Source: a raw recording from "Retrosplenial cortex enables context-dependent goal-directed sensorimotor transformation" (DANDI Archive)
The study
Thirsty head-fixed mice learn to lick for water within 1 s of a 3 ms deflection of one whisker, but only while one of two background noises plays (alternating every 20 trials); licking after a 10 ms tone is always rewarded. The authors image the left dorsal cortex to ask how context changes activity flow from sensation to movement.

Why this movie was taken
It is one of many recordings, not chosen for content, from calcium-insensitive control mice. Awake female PB198 carries tdTomato (line inferred, genotype not usable), so brightness changes reflect blood, movement or stray light, not calcium. One dF/F panel, through the skull, single cells unresolved; anterior right, lateral up, midline at bottom; top right corner is outside the brain. Pixels 27.8 µm. 200 frames, 0-29.85 s, 0.15 s apart, each averaging 15 raw frames (100 Hz). Each pixel's 25th percentile is subtracted; grey runs from -1.4% (black) to +4.6% (white); no haemodynamic, motion or bleaching correction. Pink noise throughout (whisker not rewarded). Whisker deflections at 2.9 and 23.1 s, no-stimulus trial at 12.0 s; no lick response to any. Other movements are not listed; no laser is listed.

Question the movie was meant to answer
Without a calcium signal, does brightness change over the cortex, where and when, and is any change related to the listed events?

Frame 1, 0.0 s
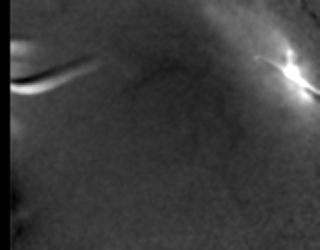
The system is the left dorsal cortex of an awake mouse, seen through the skull with its overlying blood vessels. In the task, whisker touch normally excites somatosensory cortex, and activity can then reach frontal motor areas that drive licking if the context makes the whisker rewarding. Here pink noise marks the unrewarded context. Because tdTomato does not sense calcium, this mouse cannot report that spiking. It shows what remains: haemoglobin absorbing light as vessels dilate or constrict, tissue shifting as the animal moves, and stray light. In other mice, blood-volume responses to brief sensory input build over about a second, slower than the calcium response.

At 0 s, 2.9 s before the first whisker deflection, most of the cortex sits near its own baseline, evenly grey, with only a faint darker arc in lateral cortex that may follow a vessel. The exceptions lie at the margins. A saturated spot with thin branches and a diffuse halo sits at the anterolateral edge, and a paired dark and bright curved band crosses posterolateral cortex. The pairing suggests a vessel or other edge displaced from its usual position, so the mouse may be moving; the anterior glow could be movement, blood or stray light. Neither can be a response to a listed stimulus.

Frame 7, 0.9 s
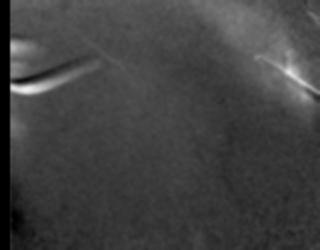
The anterolateral glow is fading with no listed stimulus, the first whisker deflection still being 2 s away. Its core weakens slightly until about 0.8 s, then drops sharply within one 0.15 s step. Blood-volume changes usually take longer, so a shift of tissue or stray light is more likely for that last step. The diffuse halo farther lateral behaves differently: it brightens by almost 1% until about 0.4 s and only then dims, so core and halo do not simply share one declining source. As the glow weakens, a thin bright line flanked by a dark edge remains, probably a vessel or bone edge still off its baseline position.

The posterolateral paired band barely changes, so it better fits a held offset than the ongoing movement I suggested earlier. Across the rest of the cortex, brightness dips at 0.2 s, then central cortex rises by about 0.6% within 0.6 s while the posteromedial corner flickers by about 1%. The lateral dark arc fades and a faint dark line appears in anteromedial cortex by 0.8 s, while an oblique bright line, perhaps a vessel, appears in posterolateral cortex from about 0.3 s. Vessels changing at different places suggest that blood contributes, although slight movement remains possible; tdTomato cannot report spiking.

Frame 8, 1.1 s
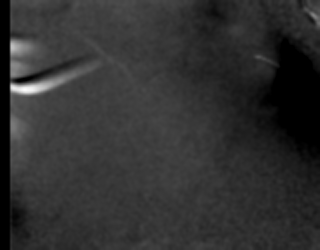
Anterolateral cortex loses light abruptly, with no listed stimulus and 1.8 s before the first whisker deflection. In one 0.15 s step the remaining glow disappears, and a broad patch falls by more than 3%, below the -1.4% floor, so its true depth is hidden. Blood volume rarely changes this much this fast, so a loss of stray light or a shadow is more likely, perhaps from the mouse moving its face or forepaw, which the frames do not show. The patch's crisp outline marks only where values reach that floor: brightness falls off gradually at both its lateral and medial sides, so the shape does not identify what casts the shadow. The same cause could explain the earlier glow, making blood less likely there too.

The posterolateral paired band stays in place and central cortex changes by only about 0.1%, so the whole brain probably did not shift. A softer dimming spreads into neighbouring cortex. In a calcium-indicator mouse, this could be mistaken for suppressed frontal activity; tdTomato shows that such a signal needs no spiking.

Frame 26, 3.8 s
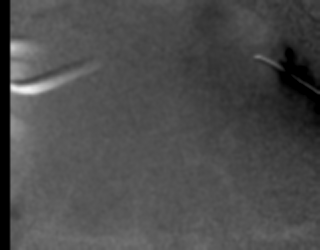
A loss of light sweeps across the anterior half of the cortex, lifts and returns, most likely because the mouse moves. By 2.0 s it has dimmed below the floor, and the posterolateral paired band thins and changes shape, so the held offset I inferred earlier was not permanent. By 2.4 s the band is back and the anterolateral glow briefly returns with its branches, then gives way to darkness again by 2.9 s. Such reversals are too fast and large for blood volume alone.

The whisker deflection at 2.9 s therefore falls while the cortex is dimming again, from about 2.6 s. In the next 0.15 s, at 3.0 s, central cortex loses another 0.2% and the midline and posteromedial corner lose 0.5-1.2%, while the posterolateral edge splits for that moment. Everything then rebounds by 3.3 s and nearly levels off as the anterior dark patch shrinks. A small touch-evoked flinch could produce that brief shift, but a similar one at 2.0 s had no touch. No focus appears over somatosensory cortex: its contrast with nearby cortex changes by no more than about 0.1%. In other work, a brief whisker stimulus likewise evoked no clear response in tdTomato mice [PMC8285666].

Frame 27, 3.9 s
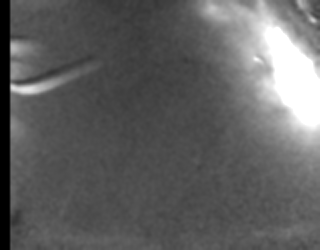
Anterolateral cortex swings from below the -1.4% floor to saturation in one 0.15 s step, about 1 s after the whisker deflection, most likely because the mouse moved its face or a forepaw and changed the stray light there. A blood explanation would need haemoglobin to leave fast enough to raise fluorescence by more than 6%, which is implausible. The glow runs along the cortical margin and fades gradually into neighbouring cortex. Structure outside the brain also changes in the same step, supporting a source beyond the tissue.

The posterolateral paired band stays put, so the whole brain did not shift. Central and lateral cortex darken only slightly, with no focus over somatosensory cortex.

Similar glows at 0 and 2.4 s preceded the deflection, so this one needs no stimulus, though a touch-evoked movement other than licking remains possible. In a calcium-indicator mouse, this could pass for delayed frontal motor activation.

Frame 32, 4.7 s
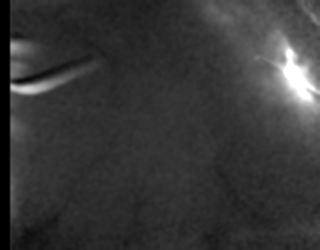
The cortex dims broadly over about 0.7 s, by roughly 0.5% centrally and 1% near the midline and posteromedial corner, where veins converge. That medial weighting suggests that extra venous blood, absorbing tdTomato light, contributes. The fall is not smooth: the cortex drops at about 4.1 s, holds until 4.4 s, then drops again between 4.5 and 4.7 s. Arteriolar dilation would usually be more gradual, so a rapid change in venous volume or slight movement could add the steps. Faint darker streaks emerge in anteromedial cortex and a dark patch in the posteromedial corner, possibly over vessels. Here the deflection was 1.8 s earlier and a probable movement followed it, so the two cannot be separated. No focus appears over somatosensory cortex, and waning stray light could also dim the field.

The anterolateral glow widens slightly until 4.1 s, then contracts towards a branched core like the one at 0 s. Its return to the same site suggests a fixed edge or vessel catching changing light, probably as the mouse settles. The posterolateral paired band stays put, arguing against whole-brain displacement.

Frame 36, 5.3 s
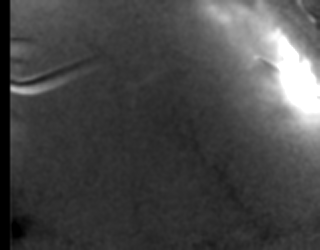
Anterolateral cortex goes from saturation to below the floor in one 0.15 s step, stays dark at 5.0 s, then returns to an even wider glow by 5.3 s. The mouse is probably still moving, so my suggestion that it was settling looks wrong. Haemoglobin could not leave and return this quickly on this scale. The inner end of the thin line keeps its place through dark and bright, so a changing shadow or stray light over a nearly fixed edge fits better than a large tissue shift.

The posterolateral band strengthens at 4.8 s, then thins and gains a second bright edge by 5.3 s, so that edge moves slightly or is lit differently; the fine texture of central cortex does not jump with it. Central cortex itself dims a further 0.4% by 5.0-5.1 s, and an oblique dark line sharpens in anteromedial cortex at the same time. It is probably a vessel holding more blood, with the spreading shadow adding to the broad dimming.

This swing comes about 2 s after the deflection and resembles the one before it, so a link to the whisker is weak.

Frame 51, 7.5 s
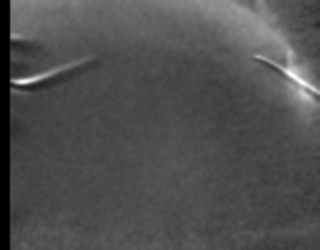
Cortical veins probably give up some of the blood they had gained. Central cortex brightens by about 1% from 5.3 to 6.3 s, and the oblique anteromedial line that was dark at 5.3 s becomes a bright streak along nearly the same path. The dark posteromedial corner also turns bright, with a curved branch leading from it. Vessels holding less haemoglobin would let more tdTomato light escape. In other mice, the large veins draining to the midline lose haemoglobin rapidly when locomotion begins [PMC11931294]; running was not measured here, but a movement-linked venous change is plausible. A single-signed streak fits this better than a displaced edge, which tends to give paired dark and bright lines, although stray light may contribute to the quick rise by 5.7 s. The streaks have faded by about 7.1 s, so this looks like a rebound over about a second.

Anterolaterally, the glow contracts, darkens briefly at 6.0 s, then returns weakly by 6.5 s and stays nearly steady to 7.5 s. The posterolateral band reverses its bright and dark sides at 6.2 s and stays reversed, so that edge took up a new position. No listed event coincides; the deflection was over 2.4 s earlier.

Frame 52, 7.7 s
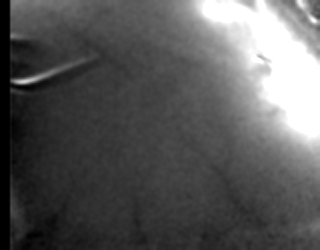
Stray light probably floods anterolateral cortex again as the mouse moves, 4.8 s after the whisker deflection and with no listed event. In one 0.15 s step the cortical margin goes from a faint glow to broad saturation, wider than in earlier episodes, and structure outside the brain brightens with it. Haemoglobin loss could not do this so fast. The inner end of the thin line stays in place but its bright and dark sides appear to swap, so that edge may have moved slightly or been lit from a new angle. The posterolateral band holds still, arguing against a whole-brain shift.

In the same step somatosensory cortex darkens by about 0.3%, the posteromedial corner by 0.8% and cortex beside the midline by 0.9%, and the oblique anteromedial line and posteromedial streaks turn dark again. The loss is greatest where veins converge, so a quick movement-driven surge of venous blood is a good candidate; arterioles usually dilate more slowly. The returning pattern, without a touch, weakens any link between the earlier dimming and the whisker.

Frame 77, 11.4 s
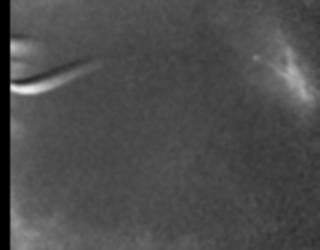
Cortical veins probably fill with blood and then hold less than before, with no touch to drive them. At 8.2 s the cortex is darker overall, and a branching tree of dark lines sharpens in anteromedial cortex. The lines fade by 8.9 s, the field brightens by about 0.4% in one step at 9.0 s, and thin bright streaks replace some of them medially by 10.2 s. The posteromedial corner stays 1-2% bright to 11.4 s, so the bright phase outlasts the dark one. The branching, mostly single-signed lines favour blood, and movement is a likely trigger.

Superimposed on this, medial and posterior cortex pulses about 1.8 times a second, by roughly 1% at the posteromedial corner and 0.3% centrally, and the draining veins pulse with it. Breathing could drive such a venous rhythm; in resting head-fixed mice it runs near 2.5 Hz and the heart at 7-13 Hz [PMC6893036], and at this frame rate a faster beat could appear slowed.

Anterolateral cortex goes from glow to below the floor by 9.5 s, then back. A dark core at 10.2 s matches the bright core at 10.8 s, so a fixed structure seems to be catching changing light. The posterolateral band flips repeatedly until 9.3 s, then holds through these swings. By 11.4 s the glow is weak and the cortex even, suggesting a calmer mouse just before the no-stimulus trial.

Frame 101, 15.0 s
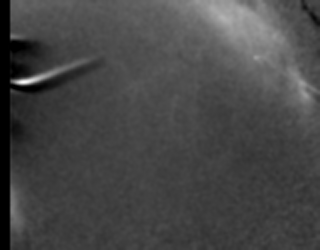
The mouse probably moves again around the no-stimulus trial, so the calm I suggested at 11.4 s did not last. Anterolateral cortex glows at 11.7 s, falls below the floor at 12.0 s and is bright again by 12.3 s; its glow then shrinks to a branched core by 13.8 s, drops briefly below the floor at 14.9 s and is weak at 15.0 s. The posterolateral edge also shifts within about 0.15 s of the trial's start, as it did just after the 2.9 s deflection, so neither change needs a touch. Stray light or a shadow remains the likeliest cause of the fast swings.

A diffuse brightening farther lateral along the margin outlasts the core, so more than one source probably contributes. The posterolateral band stays reversed from 12.3 s except for brief returns near 13.8 and 14.7 s.

Central cortex brightens by about 0.8% from 12.2 to 13.5 s, partly in one step at the end, then falls back by 14.4 s. An anteromedial vein stands out as a bright streak at 11.9 s and again at 13.5 s, without a paired dark side, so veins holding less blood probably contribute here as well.

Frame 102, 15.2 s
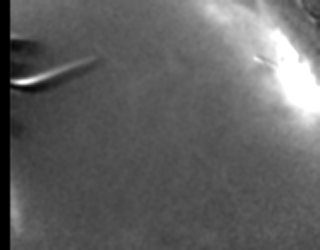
Stray light probably returns to anterolateral cortex as the mouse moves again, 12.3 s after the last whisker deflection and 3.2 s after the no-stimulus trial began. In one 0.15 s step the weak glow becomes a saturated strip along the cortical margin, and structure just outside the brain changes too. Losing haemoglobin could not raise tdTomato light by several percent so fast. The thin line regains its paired dark and bright sides while its inner end stays put, so its edge is newly lit or slightly displaced.

The diffuse brightening farther lateral rises by about 0.7% in the same step, much less than the strip, so it probably shares part of the light and is not fully separate from it. The posterolateral band holds, arguing against a whole-brain shift.

Central cortex brightens by roughly 0.3-0.4%, without vessel streaks, whereas it darkened slightly during the jumps at 3.9 and 7.7 s. Scattered light could explain part of this rise. The step also falls on an upstroke of the medial venous rhythm of about 1.8 cycles a second, which alone moves central cortex by about 0.3%, so the pulse's phase may explain the changing sign.

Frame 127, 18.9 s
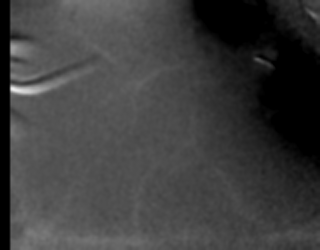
The mouse probably moves again with no listed event, and cortical veins then seem to lose blood. Anterolaterally, the glow shrinks to its core by 16.4 s, floods the margin at 17.1 s, contracts, then falls below the floor by 18.3 s. Such swings still favour stray light or shadow. The diffuse lateral patch survives at 18.3 s but is dark by 18.8 s, so the shadow probably spread laterally. That weakens the blood contribution I suggested there at 0.9-1.1 s as well.

The posterolateral band holds through the flood, weakens at 17.9-18.3 s, recovers, and reverses by 18.9 s, so that edge changed during the darkening, not the brightening.

Central cortex darkens by 17.3-17.7 s, most near the midline, then brightens by about 0.6% in a single step at 18.0 s; thin, curved bright streaks emerge over vessels by 18.2 s. At 18.9 s a bright strip runs along the midline, where the sagittal sinus lies; less venous blood could explain it. The dark-to-bright cycle thus recurs without touch. A 0.15 s rise is faster than arterioles usually change, so a sudden fall in venous volume, slight movement or changing light must carry that step.

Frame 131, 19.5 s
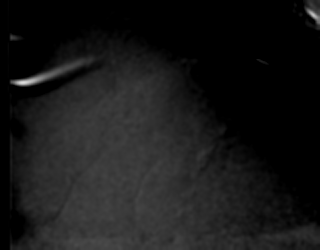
The mouse probably makes its strongest movement so far, shifting or tilting the brain under the skull or the head itself, with no listed event; the next whisker deflection is 3.6 s away. From 19.1 s, vessel lines sharpen across medial and anterior cortex, several with paired dark and bright sides. The posterolateral band peaks at 19.2 s, weakens, then reverses by 19.5 s. Unlike the earlier edge reversals, this one comes with edges over the central cortex too, which points to a field-wide displacement.

Meanwhile darkness expands from the anterolateral margin and covers all of lateral cortex by 19.5 s. Central cortex loses very roughly 0.6%, mostly in the last 0.15 s step, too fast for arterioles filling with blood. A shadow, tilt or focus change fits better.

A posteromedial vessel line, bright at 19.4 s, is dark at 19.5 s, and the posteromedial corner it drains towards loses almost 2% in the same step. Displacement alone can make a streak change sign, but a sudden rise in venous blood would darken vessel and corner together, so both remain possible. The bright midline strip weakens but largely persists relative to nearby cortex and could still be venous.

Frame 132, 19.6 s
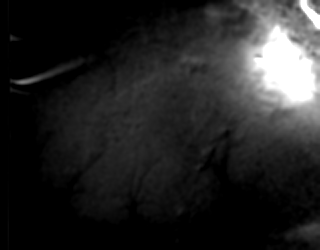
The mouse's strong movement continues, and loss of light now reaches medial and posterior cortex as well, with the second whisker deflection still 3.5 s away. In one 0.15 s step anterolateral cortex goes from below the floor to saturation, and structure outside the brain brightens too, again favouring stray light there. Central cortex dims by very roughly 0.4%, while the midline and posterior margins fall below the floor, a drop of about 1% or more.

The midline strip vanishes except near its anterior end, but the medial cortex beside it falls by about 0.8% at the same moment, so most of that loss is shared and says little about what made the strip bright.

Dark, branching lines widen towards the midline, probably over veins draining to the sagittal sinus. In other mice, body movement shifts the brain and raises intracranial pressure (work cited in [PMC11931294]), although those midline veins there first lost haemoglobin as locomotion began. A venous surge may therefore contribute here, but tilt or shadow better explains the unbranched dark margins. The posterolateral band dims and thins, and a faint second edge appears beside it, consistent with further displacement.

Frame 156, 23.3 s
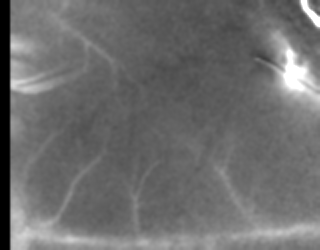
Cortical arteries and veins probably change their blood content in sequence as the strong movement subsides. After a brief recovery at 19.8-20.0 s, veins draining towards the midline and the sinus region turn dark again, and at 20.6 s central cortex reaches about -1%, its lowest level so far. From about 20.9 s a separate set of central branches darkens, deepest at 21.6-22.5 s and then fading; these are probably dilating arteries. From 21.3 s the vein tree turns bright, is complete by 22.1 s and persists to 23.3 s while the midline strip keeps brightening. Movement commonly dilates cortical arteries in awake mice [PMC7556878]; the extra flow could leave venous blood better oxygenated, or the veins may hold less blood. Opposite changes in the two trees are hard to explain by lighting or displacement.

Movement and stray light still contribute: the anterolateral glow floods, contracts and gains a brief lateral dark patch at about 22 s, and the posterolateral band flips at 20.3 and 20.6 s.

Central cortex gains about 1.9% from its low by 23.3 s, but the rise was well under way before the 23.1 s deflection. About 0.15 s after that deflection the posterolateral edge splits for one moment; a touch-evoked flinch could do this, but such shifts are common. Somatosensory cortex shows no focus.

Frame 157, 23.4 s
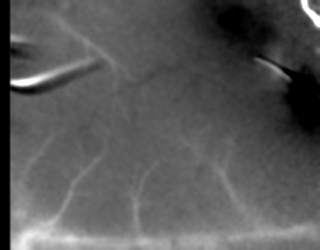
The mouse probably moves just after the second whisker deflection. The posterolateral edge had already split about 0.15 s after the touch, and now, in the next 0.15 s step, it becomes a strong bright-dark pair while anterolateral cortex goes from saturation to below the floor and a separate, softer dark patch appears farther lateral. Haemoglobin could not accumulate this fast, so a shadow or lost stray light remains likelier. The central vessels do not visibly move with the edge, so whole-brain displacement is not shown.

The bright vessels draining towards the midline barely change through this swing. That strengthens the case that they reflect venous blood rather than lighting or displacement.

The timing allows a touch-evoked movement: the first deflection was also followed within about 0.1-0.3 s by a brief edge shift. But the no-stimulus trial began with one as well, and many others had no listed event, so the link is not specific to touch. Somatosensory cortex still shows no focus; its contrast with nearby cortex changes by no more than about 0.1%. With a calcium indicator, this drop could pass for rapid touch-evoked frontal suppression.

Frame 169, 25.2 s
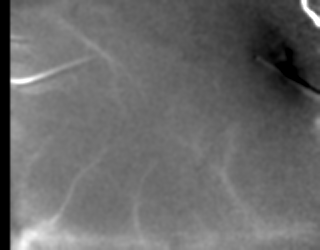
The veins draining to the midline probably stay low in blood, or carry better-oxygenated blood, throughout this interval. They remain bright against nearby cortex, with only slight weakening by 25.2 s, as the anterolateral shadow deepens and lifts; the midline strip itself loses nearly half of its contrast, as if the sinus is returning towards baseline first. The anteromedial vein fades at 24.0 s and returns soon after, and the posteromedial corner swings between roughly 1% and 3%, in step with the venous rhythm of nearly two cycles a second.

The dark central branches finish a gradual fade that began before the deflection, over more than a second. That time course fits arteries relaxing after dilation better than a displaced edge.

The mouse probably keeps making smaller movements. Anterolateral darkness moves laterally by 23.7 s, deepens at 24.0-24.3 s, lightens by 24.8 s, then returns as a narrow branched core by 25.2 s. The posterolateral band loses its dark side by 23.7 s, then stays nearly fixed, so it does not follow these swings.

Central cortex brightens by very roughly 0.4% by 2.1 s after the deflection. Somatosensory cortex shows no focal dimming, as touch-evoked added blood would probably produce; a small response could still be hidden.

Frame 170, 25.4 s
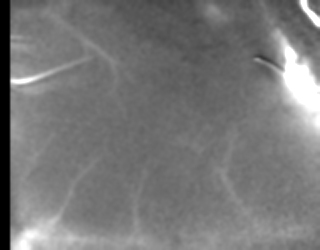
The mouse probably moves again, 2.3 s after the second whisker deflection, returning stray light to anterolateral cortex. In one 0.15 s step the branched dark core gives way to a saturated strip along the cortical margin, far too fast and large for haemoglobin leaving the tissue. The thin line bounded the darkness, but the glow spills across it, so shadow and light probably arrive by partly different paths. A small, soft bright patch also appears at the lateral edge, apart from the main glow, perhaps a second patch of stray light.

The posterolateral band holds, and the veins draining to the midline stay bright, though slightly fainter. Their blood signal therefore continues largely independently of this swing.

A dark-to-bright jump also came about 2.4 s after the first deflection, but similar jumps occurred without touch, so the match is probably chance. Somatosensory cortex shows no focus.

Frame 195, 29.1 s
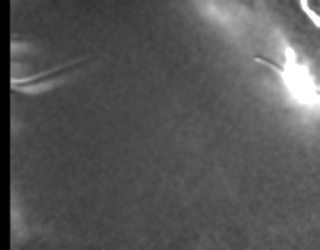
Cortical vessels probably refill with blood, then briefly empty again. The bright veins draining to the midline weaken by 26.0 s and are almost gone by 26.6 s, while central cortex dims by very roughly 0.9%, and by about 1.6% at 27.6 s, consistent with more haemoglobin absorbing tdTomato light. The fall takes about 2 s, slow enough for blood volume. The return does not: at 28.4 s the whole cortex brightens by about 0.7% in one 0.15 s step, with faint bright lines along several of the same veins, and at 29.1 s it drops by 0.4% in another single step as those lines weaken. Arterioles usually change more slowly, so a sudden shift of venous blood is likelier than arterial constriction. The posterolateral band holds its split form from 27.3 to 28.5 s, so displacement explains that return poorly.

The mouse probably moves around 27.2-27.3 s, when stray light floods the anterolateral margin and joins the lateral patch. Central cortex stays dark, so scattered light contributes little there. The lateral patch remains diffuse as the anterior glow contracts. The band changes at the same time, so that edge shifted as well.

The dimming begins over 2 s after touch, without a somatosensory focus, and similar cycles occurred without touch. A late touch-evoked contribution remains possible, but this trial cannot isolate it.

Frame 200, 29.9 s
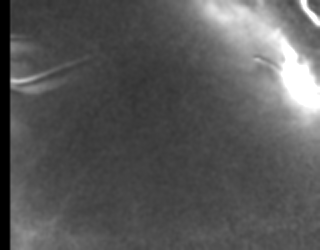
The mouse probably moves once more, over 6 s after the last whisker deflection, and stray light again floods anterolateral cortex. The margin jumps to broad saturation in one 0.15 s step, peaks around 29.4-29.6 s, then contracts towards its core. That fast rise is implausible for haemoglobin loss. The lateral patch brightens and fades with the main glow, so the two probably share a light source in part.

Central cortex instead dims by very roughly 0.3-0.4%, while the posterolateral band holds, so scattered light and whole-brain displacement explain little there. A small blood gain is possible, but the venous rhythm alone moves this region by about 0.3%. The posteromedial corner brightens unevenly with faint streaks, perhaps veins holding less blood, and it too rises and falls with that rhythm.

Over these 30 s, tdTomato brightness changed without any calcium signal: fast swings anterolaterally, a rhythm of nearly two cycles a second in the veins and medial cortex, and slower changes over vessels and central cortex. Somatosensory cortex showed no focal response to either touch. A brief shift of the posterolateral edge followed both touches, but also the no-stimulus trial, so it was not specific to touch; two touches cannot exclude a small response.

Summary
The cortex sends no calcium signal here: tdTomato light reports haemoglobin absorption, tissue movement and stray light. Anterolateral cortex repeatedly gains or loses several percent within 0.15 s (1.1, 3.9, 4.8, 7.7, 12.3, 15.2, 19.6, 23.4 and 25.4 s), often between saturation and the floor. Haemoglobin cannot change that fast on this scale, so the mouse probably moved and altered a shadow or stray light. The posterolateral edge jumps at partly different times, usually without the central vessels moving; only at about 19.1-20.6 s do edges across the cortex show clear displacement. Central cortex changes by roughly 0.5-1.9%: it dims at 4.7 s, brightens by 6.3 s, falls to its lowest level at 20.6 s, then brightens to 25 s and dims again by 27.6 s. Blood probably contributes, though some steps are too quick for arterioles. Veins and medial cortex also pulse about 1.8 times a second (about 1% posteromedially, 0.3% centrally). After the strongest movement, central arteries darken from 20.9 to 22.5 s and fade, while veins draining to the midline turn from dark (20.3 s) to bright (22.1-25.4 s) and are almost gone by 26.6 s.

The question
Partly. Brightness clearly changes without a calcium signal: fast and large anterolaterally (3.9, 19.6, 29.3 s), and smaller over veins and central cortex (4.7, 23.3 s). A link to events is not shown. The 2.9 s deflection fell while the cortex was dimming again, and the one at 23.1 s on a brightening already under way by 22.6 s. The posterolateral edge shifted briefly within about 0.1-0.3 s of both touches, and anterolateral light fell at 23.4 s. But the no-stimulus trial also began with an edge shift (12.2 s), such shifts fill about a fifth of the record, and in another recording of this mouse they did not follow two of three touches that soon. A small flinch remains possible, but is not specific to touch here. Somatosensory cortex showed no focus: its contrast with nearby cortex changed by no more than about 0.1%, against more than 1% within 0.3 s in a calcium-indicator mouse. This agrees with other work, where brief whisker stimulation evoked no clear tdTomato response [PMC8285666]. Two touches, neither followed by a lick response, cannot exclude a small response or reveal signals tied to rewarded licking.

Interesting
1. After the strong movement, central arteries darken and midline-draining veins brighten about half a second later. Dilated arteries could feed better-oxygenated blood to the veins, or the veins could hold less blood; in other mice such veins lose haemoglobin as locomotion begins [PMC11931294]. I am fairly confident that blood is involved, since the two trees change in opposite directions and the veins stay bright through the lighting swing at 23.4 s, but not which mechanism. Reflectance at an isosbestic and an oxygen-sensitive wavelength, after image registration, would separate them.

2. The venous rhythm near 1.8 Hz covers medial and posterior cortex and is strongest where veins converge. Breathing is a likely driver, but a faster breath or heartbeat could appear slowed at 6.7 frames a second. The 100 Hz frames with a breathing sensor would settle it.

3. Anterolateral light returns to the same branched core (0.0, 4.7, 23.3 s), perhaps tracking facial or forepaw movement. Movement is likely, the body part unknown. Face video and frames without excitation light would test this, and would show whether touch evokes the brief edge shifts.

